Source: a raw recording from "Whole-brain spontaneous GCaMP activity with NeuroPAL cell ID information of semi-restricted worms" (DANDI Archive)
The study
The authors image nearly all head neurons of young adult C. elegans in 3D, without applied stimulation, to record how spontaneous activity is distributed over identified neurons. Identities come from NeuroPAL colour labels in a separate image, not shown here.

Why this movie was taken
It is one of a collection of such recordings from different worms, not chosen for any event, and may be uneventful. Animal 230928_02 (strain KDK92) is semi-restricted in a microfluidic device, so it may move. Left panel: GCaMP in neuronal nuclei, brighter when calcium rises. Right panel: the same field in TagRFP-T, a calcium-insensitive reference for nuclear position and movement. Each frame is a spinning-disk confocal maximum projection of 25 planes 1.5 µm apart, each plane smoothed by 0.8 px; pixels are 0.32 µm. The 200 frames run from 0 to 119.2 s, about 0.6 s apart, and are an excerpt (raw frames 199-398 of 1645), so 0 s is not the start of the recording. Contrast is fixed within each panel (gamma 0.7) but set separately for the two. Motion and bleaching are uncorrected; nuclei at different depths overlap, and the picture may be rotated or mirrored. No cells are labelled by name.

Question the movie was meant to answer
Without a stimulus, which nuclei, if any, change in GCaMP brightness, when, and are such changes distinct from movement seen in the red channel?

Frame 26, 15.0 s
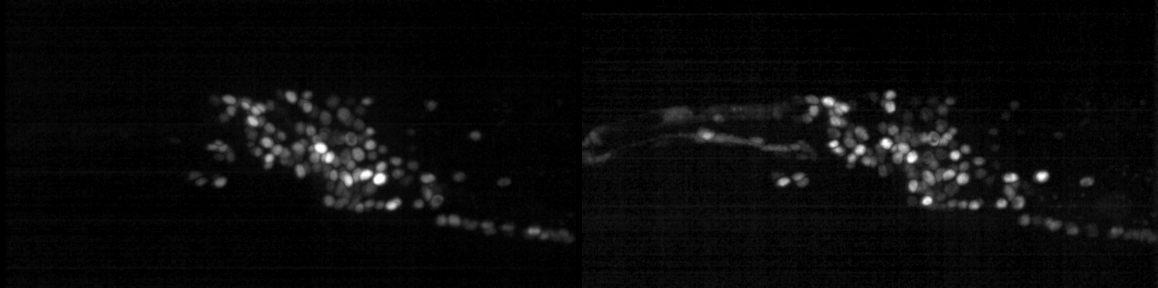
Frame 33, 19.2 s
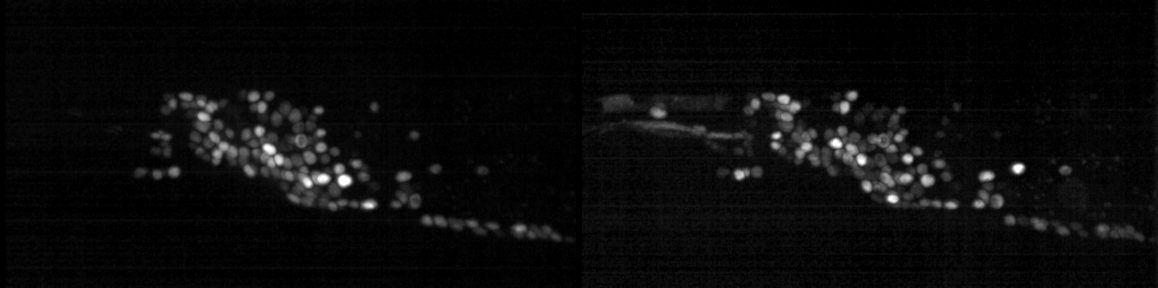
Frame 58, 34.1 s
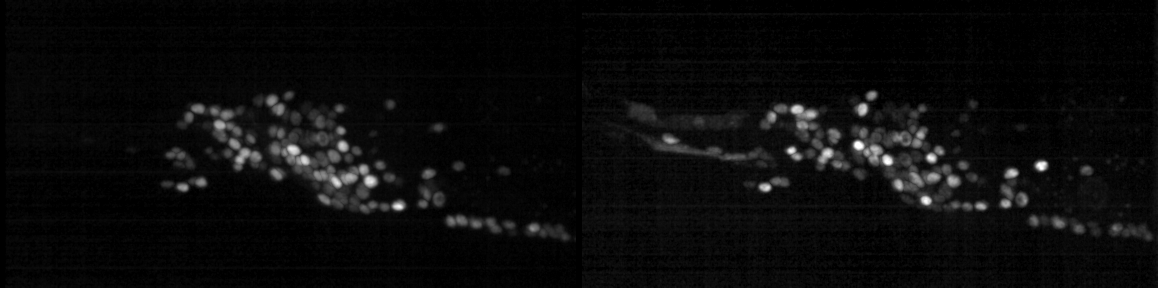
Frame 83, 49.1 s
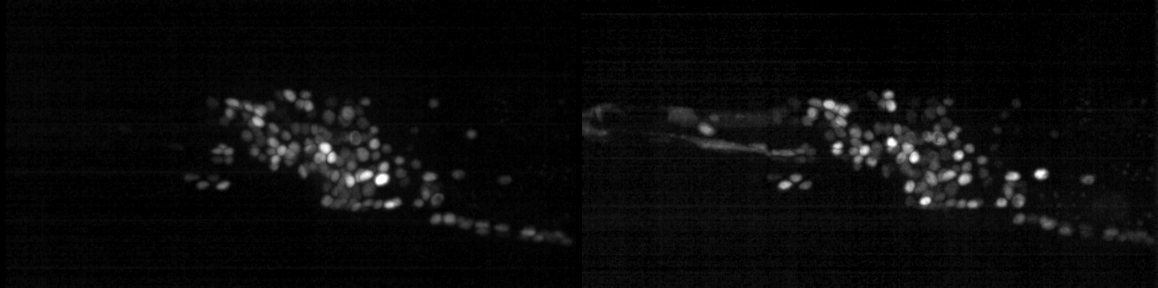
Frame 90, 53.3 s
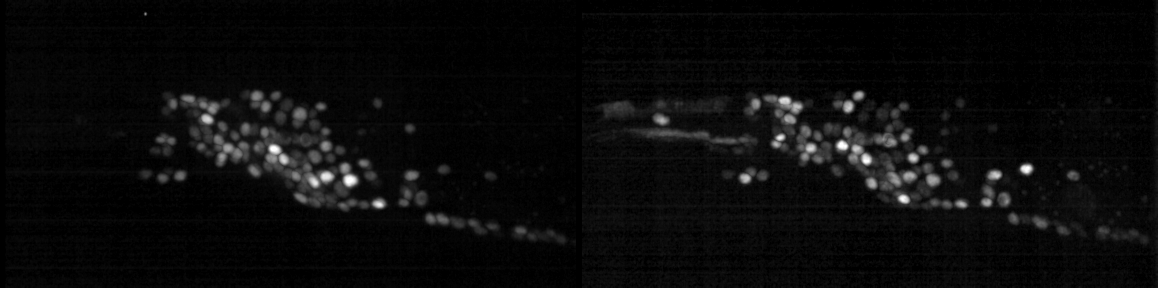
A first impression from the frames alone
Head-bend direction, unlike the fast strokes, may follow the slow network state. Frames: the nose-end tissue curls toward the presumed ventral side near 15, 20.4, 50.9, 81.5, 105 and 119 s, all with the posterior ventral neuron high. It tilts away near 30-34, 67-71 and 93-101 s, starting during or just after the second group's peaks (28, 65, 90 s) and lasting into the next rise of the first group. The notes tested fore-aft position, not dorsoventral angle, so they could have missed this. An exception weakens it: at about 111-115 s the tissue tilts away while the second group stays dim. Knowledge: in C. elegans, separate head motor neurons drive dorsal and ventral bending. Inference: the alternation may set a slow bias in head bending, or bend-related feedback may help shift the network.

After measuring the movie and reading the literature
Head flips near peaks of slow brain rhythm
In one worm the head bent away from the presumed belly side about two seconds after each of three slow activity peaks, but it also did so four times with no such peak, and none of five other worms showed the same link, so whether brain state sets head posture is undecided.

The strongest tests go against the proposal as worded. Head angle does not follow the level of the slow network state (r = 0.04 with G2, p = 0.87; -0.24 with G1, p = 0.34), and lagged and phase fits are no better than shifted data (p = 0.19 and 0.09). Only 3 of 7 dorsal bends start at a peak of the second group, and 0 of 5 other animals show the later relation. The deciding test, all 1645 frames against named cells, could not be run on this excerpt.

The ingredients are real. After registration, two groups of nuclei alternate (r = -0.85); G2 peaks at 27.6, 65.3 and 89.8 s. The nose is either curled to the presumed ventral side or tilted away, at the times the first reader gave, in the 78 frames where it can be measured.

What remains is a post-hoc link to turning points. The largest dorsal step near each peak comes 2.3-2.4 s after it, in 3 of 3 cycles, though the search was confined to a window around each peak. Angle correlates with the rise of G1 (r = 0.57, circular p = 0.022; p = 0.032 over four regressors and short lags). The relation reverses in the last segment (-0.41), and the equally simple -dG2/dt gives p = 0.055 by shifts. Fore-aft position also has a lagged relation to G2 (p = 0.017), so the contrast with the strokes is not clean.

Could the processing make this? A maximum projection merges depths, gives only the in-plane part of a bend, and cannot separate bending from head roll; planes within a volume are taken at different moments. These could distort angles and the small G1 signal, whose red derivative shares the relation (r = 0.51); clipping of bright nuclei was not tested. They are unlikely to make G2's two- to threefold rises, which begin about 10 s before the step. Excerpting leaves three cycles, few enough for chance alignment. The nose is mainly visible when retracted, but the pharyngeal landmark is visible throughout.

The nearest opened paper, PMC7014571, already has a slow forward/reverse cycle governing head-motor neurons, with a dorsal or ventral turn signal at every AVA fall. PMC13246447 describes state-dependent head steering, and PMC13661047 opposed AVA and RME. The record does not mention bending. Left as new would be a dorsal step at the other switch, near the start of the G1 rise, in one animal. Cell identities, cause and direction are inferred or untested. Coupling and coincidence are about equally likely.

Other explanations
1. Coincidence of two slow signals, about 40%. For: null level, lag and phase tests (p 0.09-0.87), 4 unmatched dorsal episodes of 7, three cycles, 0 of 5 repeats. Against: similar latency in three cycles, max-stat p = 0.032.
2. Movement, overlap, clipping or bleed-through in brightness, about 10% for G1, about 5% for G2. For: the derivative of RED in the G1 nuclei also correlates with angle (r = 0.51, nearly as strong as raw GCaMP, 0.58); G1 nuclei are among the brightest and display clipping there was not tested (0.02% of all pixels saturated). Ventral-cord nuclei 75 and 79 have red signal that jumps with movement. Against, for G2: 2-3x changes beginning about 10 s before the dorsal step, red derivative only -0.22.
3. Visibility bias: nose curls are seen mainly when the head is retracted (78 of 200 frames). Against: the steps also appear in the always-visible pharyngeal landmark, and the correlation survives regression on fore-aft position.
4. Bend feedback drives the state. Untested. The step is within about 1 s of the G1 minimum, but follows the G2 peak, so it does not start G2's decline.

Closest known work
Nearest: PMC7014571 (Kaplan 2020; opened, passages read). Same: a slow nervous-system-wide cycle (about 0.05 Hz) sets forward/reverse state and constrains head-motor neurons; SMDV in ventral and SMDD in dorsal turns; every AVA fall is coupled to an SMDV or SMDD rise. Differs: the turn is at AVA fall, whereas the dorsal step here is near the start of the G1 rise; their animals were freely moving or immobilised, with named cells.
PMC13246447 (directed turning, 2026; opened, passages read). Same: head-steering neurons encode dorsal/ventral curvature in a way that depends on forward or reverse state. Differs: freely moving, odour navigation, named cells.
PMC13661047 (global activity framework, 2026; opened, passages read). Same: opposed AVA/RME clusters and SMDD/SMDV clusters in a restrained worm. Differs: no head posture in the passages read.
Abstract only: PMC8439659 and PMC12637446, PMC4854516.
Left as new, if real: a dorsal step about 2.4 s after the peak of the second group, in one semi-restricted animal.

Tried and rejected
Flow-only tracking missed the anterior soma by several pixels and was replaced by local template matching. Soma angle was dropped: r = 0.52 with the pharyngeal landmark. Near-nose offset was rejected: r = -0.63 with the far-nose measure, so it probably picked up other tissue. An earlier angle (soma and pharynx averaged) against PC1 gave r = -0.30, max lag p = 0.15, phase p = 0.20. Single-nucleus levels against angle: 7 of 73 at p < 0.05 (about 4 expected), partly ventral-cord nuclei (75, 79) whose red jumps with movement. In other movies 2/58, 12/95, 6/64, 24/74 and 16/87 nuclei reach p < 0.05; not corrected for shared slow trends, so not used as evidence.

